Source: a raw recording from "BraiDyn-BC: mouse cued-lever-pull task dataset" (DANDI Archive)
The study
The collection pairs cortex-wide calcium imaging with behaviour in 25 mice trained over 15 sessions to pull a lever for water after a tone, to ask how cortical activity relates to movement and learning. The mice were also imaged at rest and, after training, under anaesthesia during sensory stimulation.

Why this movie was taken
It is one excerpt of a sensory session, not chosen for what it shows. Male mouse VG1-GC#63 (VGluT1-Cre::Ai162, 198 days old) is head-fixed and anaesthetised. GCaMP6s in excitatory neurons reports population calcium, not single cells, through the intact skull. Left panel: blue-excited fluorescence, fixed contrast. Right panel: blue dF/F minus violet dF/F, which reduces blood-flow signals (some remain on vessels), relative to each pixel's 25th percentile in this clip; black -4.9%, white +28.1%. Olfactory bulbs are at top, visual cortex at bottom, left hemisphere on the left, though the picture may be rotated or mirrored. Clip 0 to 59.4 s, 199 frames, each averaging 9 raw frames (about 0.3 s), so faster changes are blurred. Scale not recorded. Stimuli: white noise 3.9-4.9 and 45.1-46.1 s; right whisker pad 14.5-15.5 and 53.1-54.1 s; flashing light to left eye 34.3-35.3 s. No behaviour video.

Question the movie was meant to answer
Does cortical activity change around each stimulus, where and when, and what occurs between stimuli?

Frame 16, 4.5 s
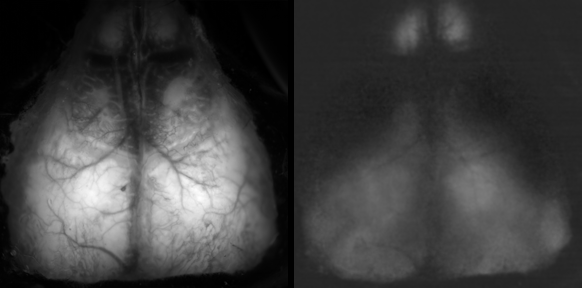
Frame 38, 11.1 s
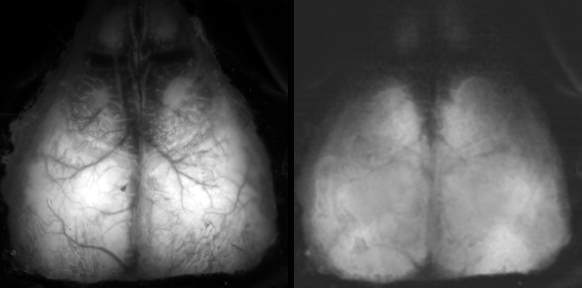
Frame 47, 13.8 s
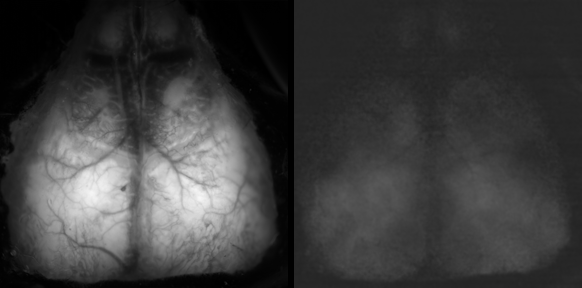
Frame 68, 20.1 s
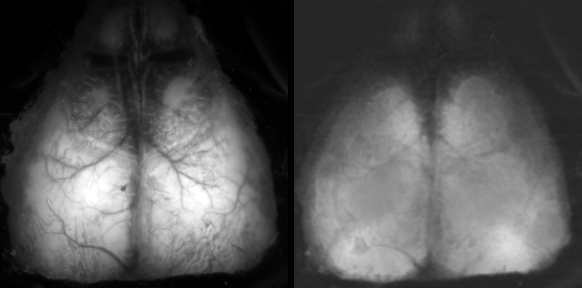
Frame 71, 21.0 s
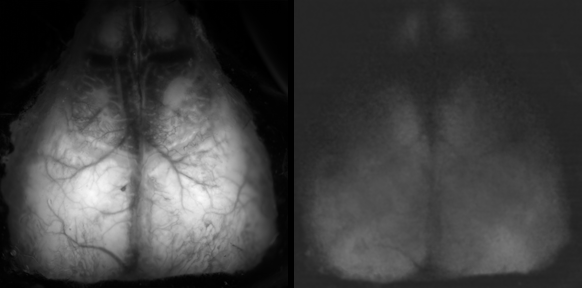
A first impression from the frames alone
Each stimulus, whatever its modality, is followed by an early restart of cortical activity, with a lag that may depend on modality. Seen in frames: after whisker input the cortex turns upward within about 0.3 s (14.4 to 14.7 s; 53.1 to 53.4 s). After noise a clear regrowth appears about 0.8-0.9 s after onset (4.8 s and 45.9 s). After light it appears about 1.4 s after onset (35.7 s). Four of the five restarts begin before or at a shallow trough, cutting the silent phase short. Among the clearest unstimulated cycles, an equally quick restart is seen around 25.2-25.8 s. Inference: any sensory volley may shorten the down state through non-specific thalamic or arousal pathways, with the lag set by how strongly each modality drives cortex. With five trials and frequent spontaneous waves, chance is not excluded.

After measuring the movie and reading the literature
Whisker stimulation, not every stimulus, restarts cortical waves
In 8 of 8 trials in three anaesthetised mice, stimulating the whiskers was followed within about half a second by a rise in activity across both sides of the cortex, whereas noise (2 of 8) and light (0 of 6) were followed this quickly no more often than chance and instead gave local responses.

The tests this idea most needs could not be run: the full session at raw frame rate, lights of different length, and the actuator's sound without touch. What follows rests on 22 stimuli in four one-minute clips from three mice.

Under anaesthesia the cortex swings between active and quiet phases every few seconds. The first reader proposed that any stimulus brings the next active phase forward, with a lag set by modality. The upturns are in the pixels, but this cortex restarts often by itself, so I compared stimuli with unstimulated moments at the same level and slope.

Whisker stimulation passes: in 8 of 8 trials the next upturn came within one 0.3 s bin, against 21% of matched moments (p<0.0001), and 6 of 6 without the main clip. Two of the eight were notches on ongoing waves, and the p-value for single mice ranges up to 0.09. Both hemispheres rise almost together, with a small left-barrel excess in 7 of 8.

Noise (2 of 8, p=0.61) and light (0 of 6, p=1.0) do not pass, and their lags do not differ from each other (p=0.10; 0.70 phase-adjusted). The main clip alone favours the first reader (p=0.017 to 0.042 within 2 to 5 bins), and noise plus light within five bins gave p=0.06, so a weak effect is not excluded. Both stimuli did act locally: noise on paired parietal patches (p=0.0003, patches chosen after seeing maps), light on right over left visual cortex in 6 of 6 (p<0.0001).

The 1.4 s lag after light may be a delayed visual effect: occipital cortex rose above the rest in 6 of 6 trials (lag-corrected p=0.014). I picked this after seeing maps, and the two-sided form holds per mouse only in #124.

Data handling: nine-frame averaging hides any order below 0.3 s, so it could make a spreading wave look simultaneous. It and slow GCaMP6s blur the troughs, but cannot lock rises to whisker onsets. Clipping is excluded by the blue panel, and the fixed baseline cannot shift timing. Clips begin about 4 s before a stimulus and were not chosen for outcome.

The cause is untested: barrel spread, thalamus, arousal, sound or puff all remain.

The source describes two-second averaged maps (Fig. 5e caption) and, in the passages read, no timing. PMC9722264 already shows sensory-evoked slow waves in GCaMP mice, faster for touch than light. What remains is a new case: a different anaesthetic, both hemispheres, and a whisker wave that noise and light did not match.

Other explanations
1. Chance next waves. Rejected for whisker (8/8 vs 21%, p<0.0001). Adequate for noise (2/8, p=0.61) and early global light restarts (0/6, p=1.0); not proved, because n is small and 14 trials within 5 bins gave p=0.06. Likelihood for noise/light 0.7.
2. Lag set by modality. Whisker is faster than the rest (p=0.0001), but noise vs light is not different (raw p=0.10, phase-adjusted p=0.70). Likelihood of the three-step ordering 0.1.
3. Light has a separate delayed visual effect: occipital rise relative to the rest of cortex 1.2-1.8 s after onset, 6/6 positive, +0.68 vs -0.02 SD, p<0.0001 matched, p=0.014 corrected for lag. Against: region and window chosen after seeing maps; two-sidedness is significant per mouse only in #124 (right not in #63, p=0.18; left not in #48, p=0.40); raw-blue per-trial percentiles only 0.70-0.94. Likelihood that some delayed occipital effect is real 0.55.
4. Whisker wave from actuator sound, air puff or startle, not touch. Cannot be tested here; white noise did not reproduce it. The left-barrel excess favours some touch drive. Likelihood of a substantial contribution 0.25.
5. Movement, blood flow, LED or display artefact. Against: a check checks, rise within one bin, raw blue agrees. Likelihood <0.03.

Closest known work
PMC9722264 (opened) is the nearest: GCaMP mice, slow-wave state under isoflurane; touch and light evoke cortex-wide slow waves, touch faster than light, refractory period about 2 s after spontaneous waves. Same: stimulus-triggered wave, modality-dependent latency. Different: other anaesthetic, electrical paw stimulus and 10 ms flashes, mostly one hemisphere; light there recruited as much cortex as touch, while here it gave no early global wave (0/6). Left as new: this drug mixture and vibration stimulus, both hemispheres in view, whisker rises 0.2-0.8 s after a previous peak in 4 of 8 trials (not a test of refractoriness), and the contrast with noise and light.

PMC4537103 (opened): awake mouse V1, late reactivation from about 0.4 s after brief grating flashes, not evident in LFP for flashes over 200 ms. Resembles the delayed light effect; differs in state, stimulus and one-hemisphere dye imaging.

Kuroki et al. 2018 (source's ref. 32): title only, not found, not read; it may already cover multisensory slow waves.

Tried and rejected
- Pooling all 22 stimuli (p=0.034) as support for an any-modality effect: rejected, carried by whisker (noise plus light within 3 bins 36% vs 38%, p=0.70).
- First upturn detector: gave a long false lag when a rise was already under way; the replacement gives the same lags and has the same weakness, e.g. other6 24.2 s (12 bins) and 43.2 s (7 bins), where a wave was starting at the stimulus. The global rise 0-0.9 s, which does not use the detector, agrees: whisker p<0.0001, noise p=0.61, light p=0.27.
- Peak intervals as a test of shortened cycles: too few whisker intervals.
- My earlier statement that the whisker wave shows no contralateral lead: narrowed after a check (left barrel excess 7/8, small).
- My earlier bilateral-rebound probability: lowered after the per-mouse split in a check.
- Tests that could not be run: full session at raw frame rate, random times over the whole session, lights of different length, actuator sound without touch. Searches ran out, so absence from print is not established.

